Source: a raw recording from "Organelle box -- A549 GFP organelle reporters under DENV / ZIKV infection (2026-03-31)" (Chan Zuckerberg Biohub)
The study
Live A549 human lung adenocarcinoma cells, each well carrying one GFP-tagged organelle marker (SEC61B, TOMM20, EEA1, PEX3, CLTA or RAB11A), were imaged in 3D every 6 hours on a spinning-disk confocal. Conditions were two uninfected replicate wells, Dengue virus and Zika virus. With PEX3, the record lists uninfected fields (wells A4, B4) and Dengue fields (C4).

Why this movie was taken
It is one uninfected control field from well A4, one recording of a collection made to follow organelles with and without infection. Left: GFP-PEX3, a peroxisome marker, as a maximum projection that may not span the whole cell depth. Right: label-free phase of the same field, one plane, reconstructed from brightfield. There are 4 frames, at 0, 6, 12 and 18 h after the first; filming began a few hours after virus was added to the infected wells. Scale 0.352 µm per pixel. GFP is reduced in size and shown with fixed contrast and gamma 0.7; the brightest parts can saturate. Bleaching, drift and focus are not corrected. Cells can move, divide or detach unseen between frames. Nobody chose the field for what it shows; it may be uneventful.

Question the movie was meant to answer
Without virus, how do the distribution and brightness of the peroxisome signal, and the cells' number, shape and arrangement, compare across the four time points, if they change at all?

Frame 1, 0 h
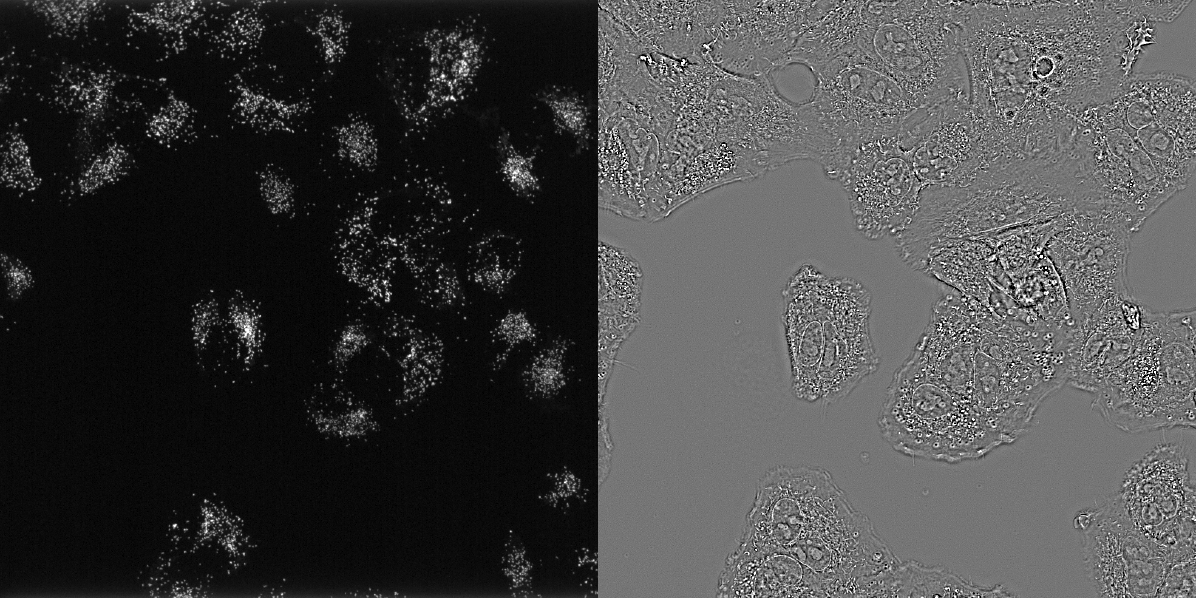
These A549 cells, a lung adenocarcinoma line with epithelial character, are growing as a partly filled sheet, and PEX3 marks their peroxisomes. PEX3 sits in the peroxisomal membrane and docks PEX19, which delivers other membrane proteins. From other work, peroxisomes break down very-long-chain fatty acids, make ether lipids, handle hydrogen peroxide and carry some of the antiviral adaptor MAVS. Cells keep their number steady by growth, fission and autophagy, and move them along microtubules. Flavivirus capsid proteins bind PEX19 and reduce peroxisomes, although a Zika capsid variant that cannot bind PEX19 still reduces them in A549 cells [PMC8874546]; this uninfected well shows how much the population varies without virus.

Most cells look healthy: they are flat and adherent, with granular cytoplasm and clear nuclei and nucleoli, joined in islands that leave about a third of the substrate open. Mid-sheet, a few thick, overlapping cells with vacuoles have drawn up above their neighbours, and a large cell beyond them holds a big round vacuole among its peroxisomes, so some cells are already unusual without virus. A small isolated unit holds two adjacent nuclei with peroxisomes on either side; it could be one binucleate cell or a tightly apposed pair, perhaps recently divided. PEX3 resolves into many separate puncta with little cytosolic haze, as expected if it is mostly in peroxisomal membranes. In many cells they crowd beside the nucleus, probably near the microtubule-organising centre. They are more scattered mid-sheet, around the nucleus of one thin, spread cell and within the thick overlapping cells next to it. Signal density differs between cells, probably reflecting expression, peroxisome number and cell thickness together.

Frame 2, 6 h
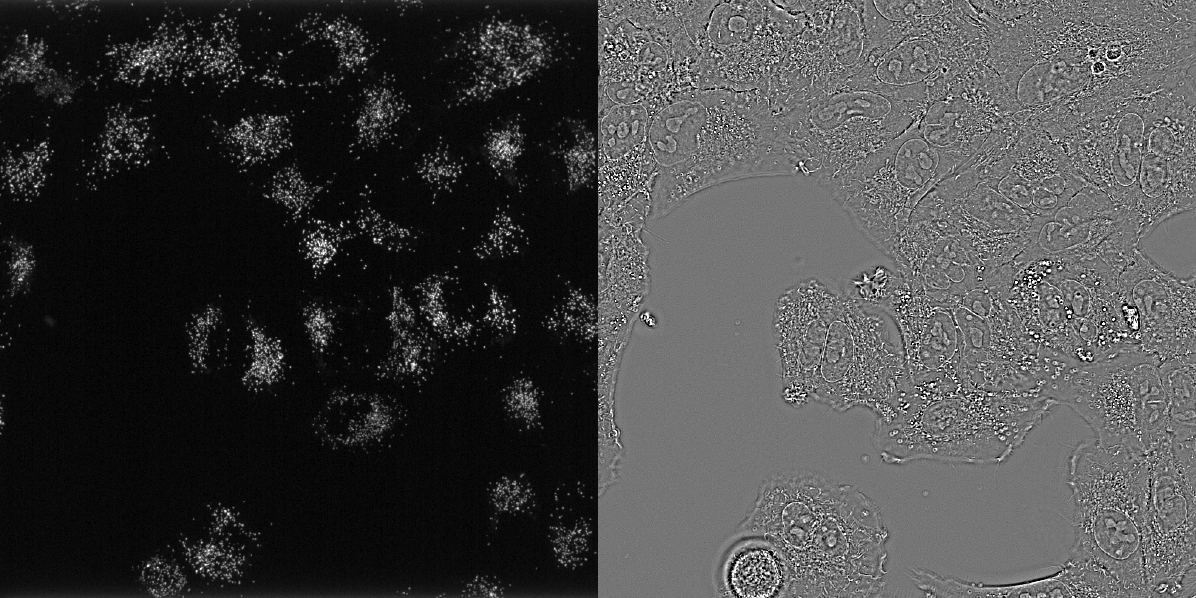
The uninfected cells keep migrating and spreading, and the islands are knitting into a more continuous sheet, with open substrate falling from about a third of the field to a quarter. The formerly isolated unit has widened and now meets the island beside it, while cells on the lower right have closed the gap between two groups. Its two nuclei remain adjacent as their peroxisome clouds move apart, so binucleate cell or pair is still unresolved.

Mid-sheet, the thick overlapping cells are no longer raised: flatter cells with clear nuclei fill that place, and compact peroxisome clusters replace much of the broad scatter. Respreading and rearrangement probably explain this, perhaps with peroxisomes drawn inward along microtubules; six-hour gaps prevent matching every cell. PEX3 remains sharply punctate, and its total rises only about as much as the area the cells cover, so there is no sign of general peroxisome loss.

At the lower island, one cell has rounded into a sphere about 20 µm across, yet retains dispersed PEX3 puncta, probably entering mitosis, although early death or detachment could look similar. Its flat neighbour shows two nuclei within one outline, so it is probably binucleate. A few mid-sheet cells also carry more refractile granules or vacuoles, possibly lipid or local stress, even without virus.

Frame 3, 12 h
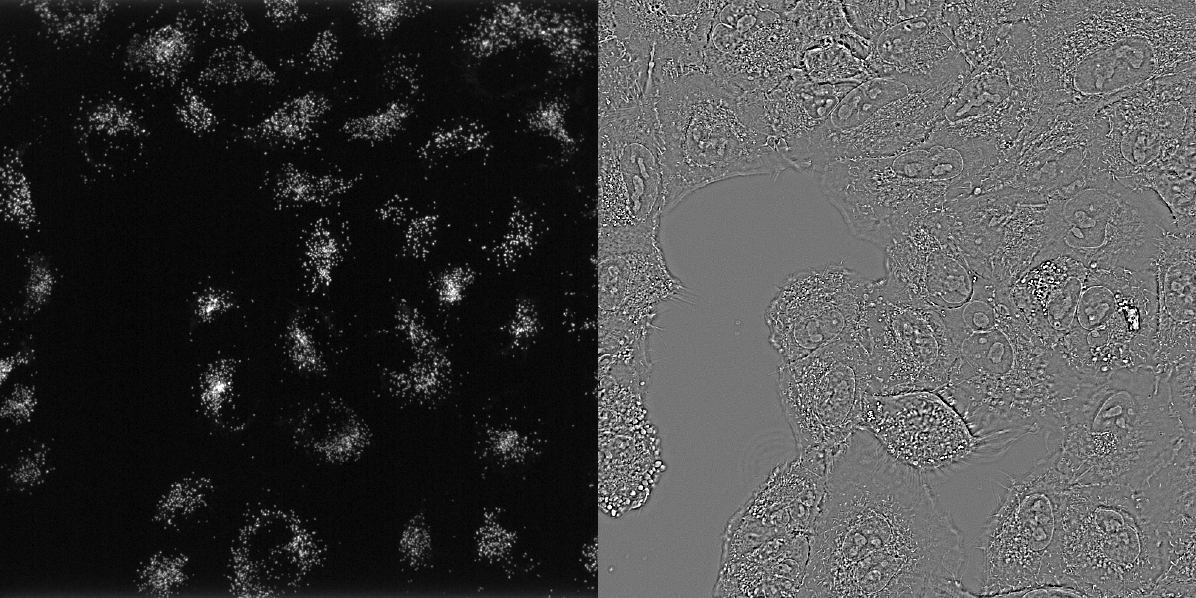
The uninfected cells keep dividing and migrating, and open substrate shrinks further, from about a quarter of the field to 15%. Where one cell had rounded up at the lower island, two smaller adherent cells now lie side by side, each with its own PEX3 cloud. This supports mitosis over death: peroxisomes dispersed through a rounded cell would be shared out between daughters, although the division itself fell between frames. Their probably binucleate neighbour has spread broadly, with peroxisomes ringing its paired nuclei as one population, and the island now touches the group above.

The unresolved two-nucleus unit now shows a boundary between its nuclei, and its peroxisomes form two compact, bright clusters, so it was most likely a pair of cells. Beside it, a formerly flat cell has contracted into a thick body trailing retraction fibres. Its PEX3 still leaves a nucleus-like void with a cluster to one side, much as before, which favours pulling in its edges over mitosis, though early preparation to divide is possible.

Other cells also change shape: a thick cell crowded with vesicles along its margin has advanced into the gap from the far side, and another has drawn up within the upper sheet. The large cell with many peroxisomes no longer shows its vacuoles. PEX3 stays punctate with no general loss, and vesicle-rich cells remain few, so any stress is local.

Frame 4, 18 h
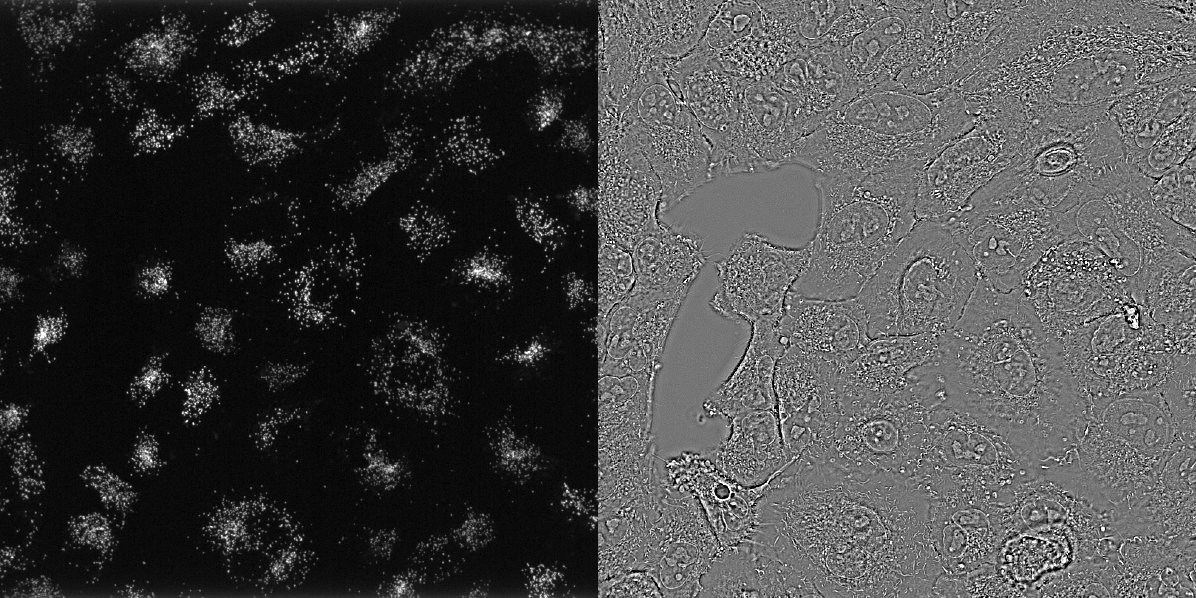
The uninfected sheet is nearly confluent: cells from both sides have advanced into the open substrate, leaving a gap almost pinched in two and covering only about 4% of the field. Where the former pair sat, more and smaller cells are now packed together, each with its own compact PEX3 cloud. Division and inward migration probably both contributed, but six-hour gaps prevent assigning daughters. The contracted cell is no longer recognisable. Flatter cells occupy its place, some with sparse PEX3 and one with a dense cluster, so it may have respread, divided or moved.

Thick cells stand at the lower gap edge, where one with a vesicle-rich margin and a large vacuole extends processes, and among the lower-right cells. The second holds only about half the PEX3 signal of the sphere that preceded the probable division, and its outline is irregular; mitotic rounding, early detachment or death remain possible. A small refractile body lies within the upper right sheet, perhaps a dying or engulfed cell. Crowding has not compacted every cell: a broad cell right of centre spreads its peroxisomes around its nucleus, suggesting that their layout follows individual cell shape.

PEX3 stays punctate, and its field total rises by about a quarter since the last frame as separate PEX3 clouds increase by about a fifth. Signal per cloud therefore holds roughly steady, consistent with peroxisome numbers keeping pace with growth; bleaching and cell height are uncorrected.

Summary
Uninfected A549 cells spread, migrate and divide until neighbours fill the available space, while each keeps a peroxisome population that must grow with it. At 0 h the cells form separate islands, with a few thick, vacuolated cells mid-sheet. By 6 h the islands are joining, the thick cells there have given way to flatter ones, and one cell at the lower island has rounded up with its PEX3 puncta dispersed. At 12 h two smaller adherent cells lie in its place, each with its own peroxisomes; division between frames is the likely explanation. By 18 h the sheet is nearly confluent.

Throughout, PEX3 remains in discrete puncta. In many cells these gather beside the nucleus, probably through microtubule transport toward the organising centre; in broadly spread cells they surround it. Fission, growth and autophagy are known to set peroxisome number, but this movie does not resolve them. PEX3 signal per cloud holds roughly steady as clouds multiply, which suggests that supply keeps pace with division. Vesicle-rich, thick or refractile cells appear in different places but remain few, so the sheet as a whole looks healthy.

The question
The movie answers much of it. Cells in the field increase: separate PEX3 clouds, a rough stand-in for cell number, go from about 38 to 44, 51 and 62, through probable division and probably inward migration. Open substrate falls from about 33% to 25, 15 and 4%. Covered area per cloud drops modestly, from about 790 to 690 µm², so cells pack tighter while some stay broad. PEX3-marked peroxisomes stay punctate in all four frames; their layout shifts between compact and spread, more in step with individual cell shape than with time. Total PEX3 signal rises about 1.6-fold, but per cloud it changes by less than 10% and per covered area by about 10%, so the field brightens mainly because it holds more cells. Cell height, focus and bleaching leave smaller changes undecided. Two other uninfected fields, one from this well and one from the other, also gained cover and PEX3 signal; so did the one Dengue field compared, which is too little to judge an infection effect.

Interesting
1. A large cell at the upper right keeps an unusually extensive PEX3 population at all four times, about three to four times the signal of an average cloud, beside a nucleus some 30 µm long. It holds large vacuoles at 0 and 6 h that are gone by 12 h. The probably binucleate cell at the lower island also carries two to three times an average cloud. Peroxisome content may scale with cell size or ploidy. Confidence is moderate for the extent, low for ploidy. Counting peroxisomes in 3D against cell volume and DNA content would test it.

2. The cell that rounded at 6 h kept many dispersed puncta; in HEK293 and HeLa cells peroxisomes instead cluster at the spindle poles in mitosis, which would share them equally [PMC2633614]. The probable daughters at 12 h show similar puncta counts, but one has about 1.7 times the PEX3 signal, so equal inheritance is not established; unequal growth, thickness or the field edge could also explain it. Confidence is moderate for division, low for equality. Imaging every few minutes with a DNA marker, counting puncta at cytokinesis, would separate them.

3. Granule-rich cytoplasm persists in one mid-right area from 6 to 18 h, where a thick vacuolated cell lay at 0 h, with compact PEX3 clusters nearby. The brightest particle there stays fixed at all four times and is probably debris. Lipid droplets working with peroxisomes or degradative vacuoles could explain the granules; lamellar bodies are less likely, as A549 cells were found to form them only after about three weeks of long-term culture [PMC5085087]. Confidence is moderate for persistence, low for identity or any link. Neutral-lipid and lysosome dyes with PEX3, plus measured contacts, would help.

